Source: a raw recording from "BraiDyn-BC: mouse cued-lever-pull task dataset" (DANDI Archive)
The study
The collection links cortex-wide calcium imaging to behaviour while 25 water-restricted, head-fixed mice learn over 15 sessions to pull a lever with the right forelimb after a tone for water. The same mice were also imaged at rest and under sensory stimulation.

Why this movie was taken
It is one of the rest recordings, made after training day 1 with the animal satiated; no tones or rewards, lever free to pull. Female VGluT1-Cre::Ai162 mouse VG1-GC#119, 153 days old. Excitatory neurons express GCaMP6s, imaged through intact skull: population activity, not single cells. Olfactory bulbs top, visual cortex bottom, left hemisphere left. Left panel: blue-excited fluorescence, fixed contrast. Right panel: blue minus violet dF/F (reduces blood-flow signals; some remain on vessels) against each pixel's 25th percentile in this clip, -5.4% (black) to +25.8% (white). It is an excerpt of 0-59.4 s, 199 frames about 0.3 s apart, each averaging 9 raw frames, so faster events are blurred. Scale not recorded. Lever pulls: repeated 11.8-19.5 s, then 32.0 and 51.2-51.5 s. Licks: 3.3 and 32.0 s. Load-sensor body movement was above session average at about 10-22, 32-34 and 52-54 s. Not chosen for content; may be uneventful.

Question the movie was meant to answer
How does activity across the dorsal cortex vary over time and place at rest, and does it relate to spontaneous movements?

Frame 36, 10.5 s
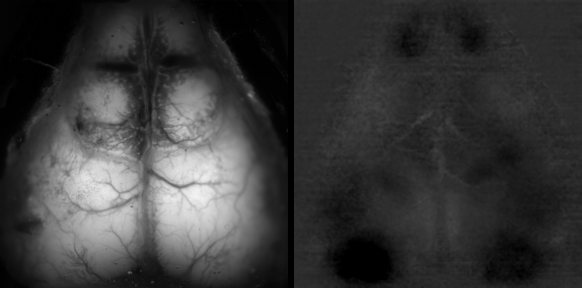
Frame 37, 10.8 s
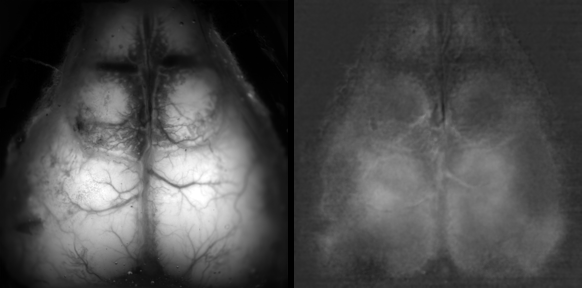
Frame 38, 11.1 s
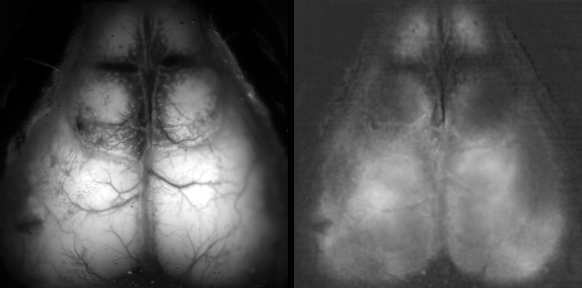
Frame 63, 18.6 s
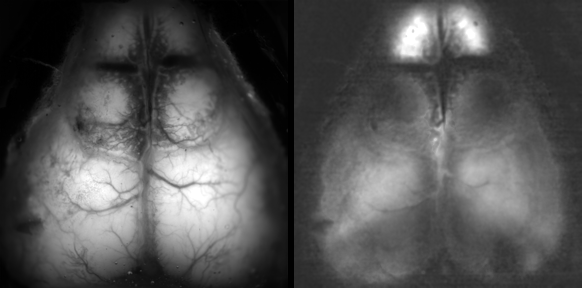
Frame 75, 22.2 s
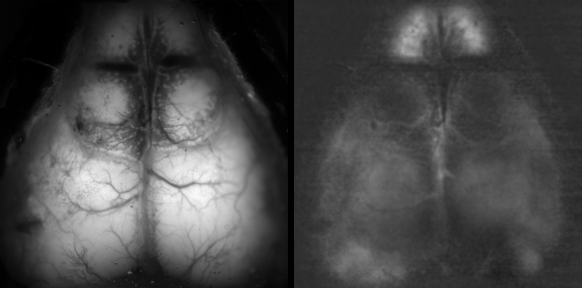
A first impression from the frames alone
A midline frontal-retrosplenial state with limb somatosensory cortex low precedes both movement onsets and a movement-free visual burst. Seen: frontal and retrosplenial cortex are active while paired somatosensory areas are at or below baseline at 9.6-9.9 s (about 1 s before the 10.8 s onset), at 38.7-39.0 s (just before the 39.6 s visual burst) and at 50.7-51.0 s (just before the 51.3 s onset). At 30.0 s a similar state precedes the 31.8 s onset by nearly 2 s. At 36.3 s it occurs without an immediate burst, so it is not sufficient. The notes treat it as a recurrent rest mode, not as a shared antecedent. Inference: this default-mode-like state could be a launch point from which the network goes to movement or to an internally driven posterior activation, perhaps through a common arousal event.

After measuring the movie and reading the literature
Midline cortex state at rest, not a clear trigger
In a resting mouse, a brain pattern with the midline active and the limb-touch areas quiet is real and recurs in other mice, but it is so common during quiet moments that one minute of film cannot show that it leads to movement, and five other clips gave no sign that it does.

What could not be shown comes first. Whether this state leads to movement needs many rest sessions with pupil and face video; here there is one minute with three movements, and the tests that can be run are mixed or negative.

The state itself is real. At 9.6 s medial frontal and retrosplenial cortex rise by 4-5% while limb somatosensory cortex stays at baseline, and by 9.9 s it is below. Similar maps occur at 36.3 and 38.7 s, with a weaker one at 50.7 s. The uncorrected fluorescence shows the same rises and image shifts are negligible. The 30.0 s example is poor: it is mostly retrosplenial and visual and matches the others weakly. Maps of this kind appear in all five other movies, covering all four mice.

As an antecedent, it was present within 2.1 s before 4 of 4 named events, but also before 63% of quiet moments. Shifting the state in time gives p 0.10 for the four events and 0.18 for the three movements. Adding the three visual rises the reader left out makes it 4 of 7, as chance predicts. The result moves with the baseline chosen, from p 0.05 to 0.31.

Several measurements favour the reader. After the state, an event follows within 2.1 s in 54% of frames against 28% overall (p 0.03, uncorrected). It precedes 3 of 3 movements but promptly follows 1 of 3. In another resting mouse it accompanies a visual burst at 4.2-4.8 s without movement.

Others do not. Three of seven runs lead to nothing within 2 s. The pattern is fading, though not wholly gone, in the last frame before three of the four events. In the other five movies 12 of 33 isolated onsets followed the state, with 12.3 expected, and it came after movement at least as often as before, 16 against 11 of 29. Most of those are task clips, so a rest-only effect remains possible.

Selection explains part of the match by inference: a broad onset must start from low somatosensory signal, and some low values at 35-39 s follow the 32 s movement. Frames average 0.3 s and the baseline comes from this excerpt, so fast order and 'below baseline' are both soft.

The source passages read do not analyse this. The nearest paper opened reports a parietal-retrosplenial motif about 1 s before spontaneous forepaw movement; cingulate-somatosensory opposition is known from mouse fMRI. I read this as a common quiet-cortex state, about 65% likely, with its role before movement undecided.

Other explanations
1. True launch state for both movement and internal visual bursts. For: 4 of 4 named events; forward 0.54 vs 0.28; 3/3 before vs 1/3 after; in rec_16130974 the midline is active with SS dark at 4.2-4.8 s as a visual burst develops without movement; strong midline map at 46.5-46.8 s before an onset in rec_16130748. Against: 3 of 7 runs lead nowhere in 2 s, 4 of 7 events when all visual rises count (p 0.52), 0 of 1 isolated onset in rec_16130974, 12 of 33 pooled. About 12%.
2. Post-movement trough lowers SS and inflates the index. For: SS reaches -4.8% at 36.0 s after the 32 s movement; in other clips the state follows movement at least as often as it precedes it (16 vs 11 of 29). Against: M2 and RSC rise in their own right at 36.3 s, and 5.7-10.2 s has no recorded movement before it in the clip. About 15% as the main account.
3. A posterior trough (left V1 below -4%) is the antecedent: 3 of 4 events, but 49% of quiet times. About 5%.
4. Vessel, haemodynamic or motion artefact. Midline sinus contaminates 30 s, but ROIs avoid it, raw blue agrees and shifts are <=0.05 px. About 3% for the state.

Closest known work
Nearest: PMC12871110 (opened by passages): widefield motifs, parietal-retrosplenial motif 10 preferentially active about 1 s before spontaneous forepaw movement in control mice. Same: a posterior-medial pattern before spontaneous movement. Differs: not frontal-retrosplenial with SS low, no visual outcome.
PMC9671502 (opened by passages): self-initiated pulls decodable 3-5 s ahead, limb somatosensory most informative, pulls biased to slow-oscillation phase. Differs: no midline-up/SS-down state.
PMC10120783 (opened by passages): spontaneous locomotion preceded by marginal decreases in activation, lower anterior M2 connectivity, then a ramp elsewhere.
PMC6030071 (opened by passages): mouse fMRI patterns with cingulate (DMN-like) opposed to somatosensory/insular areas. Same opposition; sedated, no movement.
PMC6284571 (opened): transient coactivations in global calcium waves.
PMC3220684 (opening of abstract only): default-mode-like network in awake rats.
PMC9808917: not in the open collection.
Left as new: only the claim that one state precedes both movement and a movement-free visual burst, which is not established.

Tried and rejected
Tests the claim needs: base rate, circular shift at event level and other baselines, before-versus-after, other movies, all visual rises rather than one. Not runnable: pupil and face video, all rest sessions, load sensor finer than 2 s.
Fifteen thresholds, two windows. Template instead of index: main movements p 0.07, same mouse day 2 p 0.75, day 10 p 0.25. Single predictors not selective: V1 trough, SS low, M2 or RSC alone. Local 20 s baseline: hits fall to 2/3 and 3/4 (p 0.40, 0.31); median baseline: 3/3 and 4/4 (p 0.10, 0.05).
Limits: onsets in other clips come from SS rises; ROIs placed by hand; rec_16130835 has large fast swings after 33 s whose onsets may not be movements (the three isolated ones up to 31.5 s: 1 of 3). Averaging: each frame is 0.3 s, so the last frame before an onset may mix in its start (51.0 s especially) and fast order is lost. The 25th-percentile reference is set by this excerpt, so 'at or below baseline' moves with it: 9-26 state frames across references. Blue-minus-violet subtraction does not create the state.

